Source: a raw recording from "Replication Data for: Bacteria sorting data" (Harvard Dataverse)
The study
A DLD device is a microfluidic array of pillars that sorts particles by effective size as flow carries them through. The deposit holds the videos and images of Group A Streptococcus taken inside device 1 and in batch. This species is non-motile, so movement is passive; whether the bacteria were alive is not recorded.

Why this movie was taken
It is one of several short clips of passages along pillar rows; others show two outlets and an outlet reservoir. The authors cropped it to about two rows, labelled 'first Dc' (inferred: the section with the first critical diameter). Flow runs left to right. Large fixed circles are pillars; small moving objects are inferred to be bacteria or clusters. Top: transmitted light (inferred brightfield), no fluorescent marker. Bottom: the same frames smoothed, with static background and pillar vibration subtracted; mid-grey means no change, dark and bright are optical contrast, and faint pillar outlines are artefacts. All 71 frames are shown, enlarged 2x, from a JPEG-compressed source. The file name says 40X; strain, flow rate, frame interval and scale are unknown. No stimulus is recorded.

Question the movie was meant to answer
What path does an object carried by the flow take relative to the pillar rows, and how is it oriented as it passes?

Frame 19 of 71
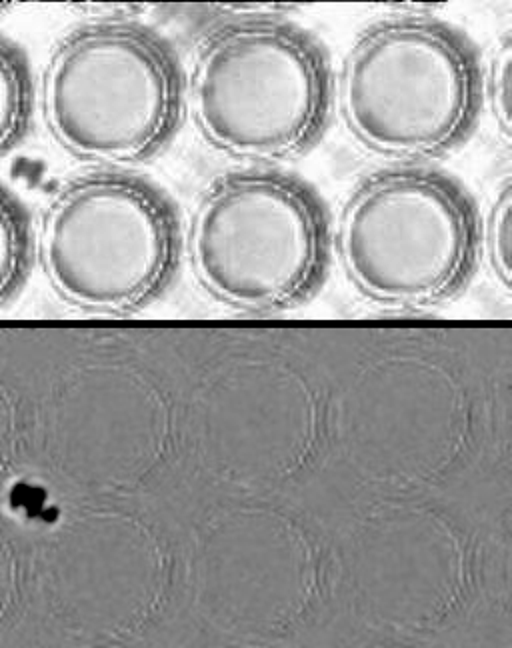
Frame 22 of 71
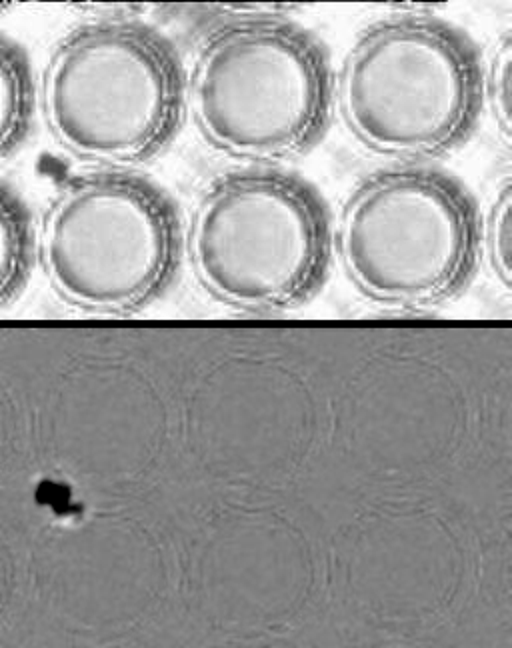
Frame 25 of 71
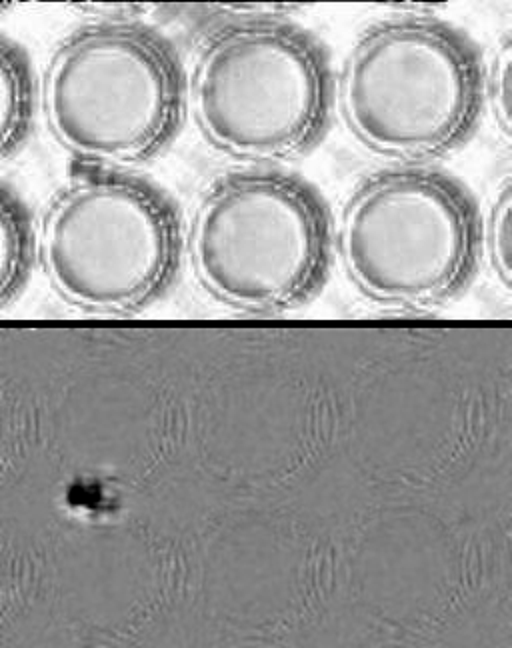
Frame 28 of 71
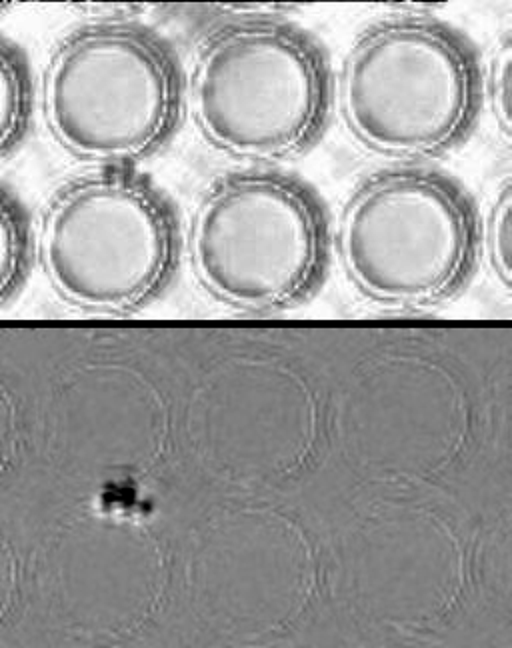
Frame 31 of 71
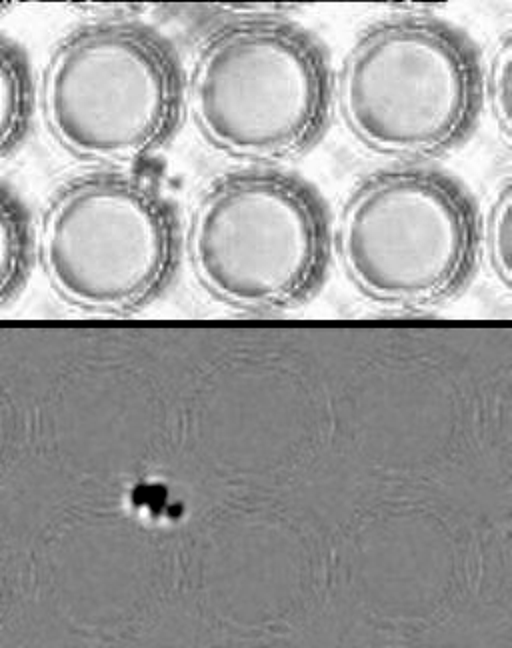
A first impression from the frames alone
Clump rocks in phase with the pillars instead of tumbling, always with the small lobe leading on the lower-pillar side. Frames: the long axis closes from about 28-36° in open space to about 15-22° in each gap, then reopens. The lobe never changes side and net rotation is near zero over three pillars. Established: converging flow aligns elongated bodies, and shear next to the lower pillar should tip the leading end down. Inference: the leading end turns up at each entrance, against that wall-shear sense, then down at each exit. Opposing torques, contact or two-sided confinement may therefore lock the posture. A locked posture would give the clump a recurring effective width, and so a defined sorting size, which a freely tumbling object would lack.

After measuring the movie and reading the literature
One clump rocks between pillars; two smaller tumble
One lobed clump of bacteria carried along nearly the middle of the lane between two pillar rows rocked by about 15-20 degrees at each of three pillars without turning over, roughly as squeezing and widening flow should make it do, while two smaller clumps nearer the lower row turned over.

One lobed clump of streptococci, carried passively past three pillars, rocks instead of turning over. On the transmitted-light panel, with pillar vibration removed, its long axis is tilted 29-37 degrees, leading end down, in open space and 14-17 degrees in the gaps, in 3 of 3 gaps. The small lobe stays in front on the lower side. A fixed-angle copy pasted along the same path is read back within 0.7 degrees, so fixed fringes and processing do not make the swing. Bending of the clump's own light by the pillar wall, and some out-of-plane rocking, remain untested.

The posture is not shown to be locked. Three pillars cannot tell a lock from a slow stretch of tumbling, and a two-dimensional viscous-flow model usually tips the body over after a few more.

The upward turn at each entrance puzzled the first reader because it opposes shear at the lower pillar. But the clump's centre runs only about one pixel below the gap midline, where the two wall shears nearly cancel. Narrowing flow lines a long body up and widening flow undoes it. The speed change alone predicts most of the swing, and the model gives similar swings with no contact. This cause is inferred. Against it, the model's best matches start on the midline or just above it, not at the measured offset; its smallest angle falls at the pillar centre, not 6-10 pixels before; and its pillar radius was chosen. Contact or a close fit therefore remains a live rival.

The one clump tracked in each of two other movies is smaller and turns over, leading end down, by roughly 80-180 degrees per pillar where it can be read. Both run below the midline in 6 of 6 gaps. The contrast fits the model, in which even a half-size body rocks on the midline and turns over away from it. One gap speaks against so simple a rule: there the tumbler was only 1.3-2.3 pixels off the midline and still turned 82 degrees, though pillar positions are uncertain by about 2 pixels. With 1 rocking and 2 tumbling clumps, size and position cannot be separated. A third movie's object is too nearly round to use.

The source paper could not be found. The nearest paper opened, on red cells, already says that orientation and tumbling change effective size in such arrays. What is left is one clear trace of familiar viscous-flow behaviour in a bacterial clump; any effect on sorting size is untested.

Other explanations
1. Two-sided contact or close-fit locking (about 18%). For: the one rocking clump is also the largest, filling 14 px of a gap of about 17-31 px (wall not optically resolved), and it drifts less than the free model at its measured offset. Against: the model gives a similar swing with no contact, and speed stays high in the gaps. Not excluded.
2. Fringes, vibration or processing as the main cause (about 4%). Against: sham error at most 0.7 deg; the lobe visibly swings about the body. Light bending by the wall was not tested and may bias gap angles by a few degrees.
3. Out-of-plane rocking seen in projection, or shape change, as the main cause (about 8%). Body appearance does change with pillar phase; correlation with one rigid template stays at 0.92 or more. A part-contribution is possible.
4. Wall shear alone: rejected as sole cause, because it turns the clump in one sense only. The upward turn at each entrance is the expected strain alignment, not an anomaly.

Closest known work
NEAREST: PMC5052630 (passages opened): red cells in DLD; effective radius depends on orientation, tumbling changes it periodically, and mismatch of cell motion with the array period sets the path. Same: orientation and effective size changing periodically among pillars. Differs: deformable cells, not a stiff lobed bacterial clump; no midline rocking in the passages read. Left as new: one measured angle-against-pillar trace of a bacterial clump that rocks, beside two that turn over.
PMC13118485 (passages opened): sphere clusters in DLD, size-based outlet probabilities; says shape affects the path and aggregates can change shape. No orientation against pillar phase in the passages read.
PMC4785430 (passages opened): says I-shaped posts rotate non-spherical particles and raise their separating size. Differs: induced rotation.
PMC8951003 (passages opened): rod-shaped E. coli in DLD by outlet; no axis tracking in the passages read.
PMC7827387 (opened): no match to the search words.
Established knowledge, not tested against a paper here: rotation of ellipsoids by strain and vorticity in viscous flow (Jeffery).

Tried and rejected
- Lower (subtracted) panel for angles: clipped on the clump.
- Second moments in gaps: threshold-dependent; replaced by template matching.
- Pillar radius 28 px in the model: aligned too strongly. Radii 22-25 px fit better, so the radius was chosen within the visible range, not measured. With no tilt the ellipse should return to its start angle but lost about 3-4 deg per pillar (less with finer steps); model drift rates are approximate.
- First midline for the other movies: the upper-pillar fit hit its search limit. Refitted; two upper pillars still fit poorly (scores 0.24, 0.29), so offsets carry about 2 px error.
- First pillar of 193159 (265 deg): near-round appearance in fringes and 2 frame steps over 45 deg; not relied on.
- 192645: my earlier 'too round' was by eye; measured in a check (interquartile elongation 1.14-1.51). Its axis reads about -60 to -45 deg early and about 0 to 25 deg late, perhaps a slow turn; not counted either way.

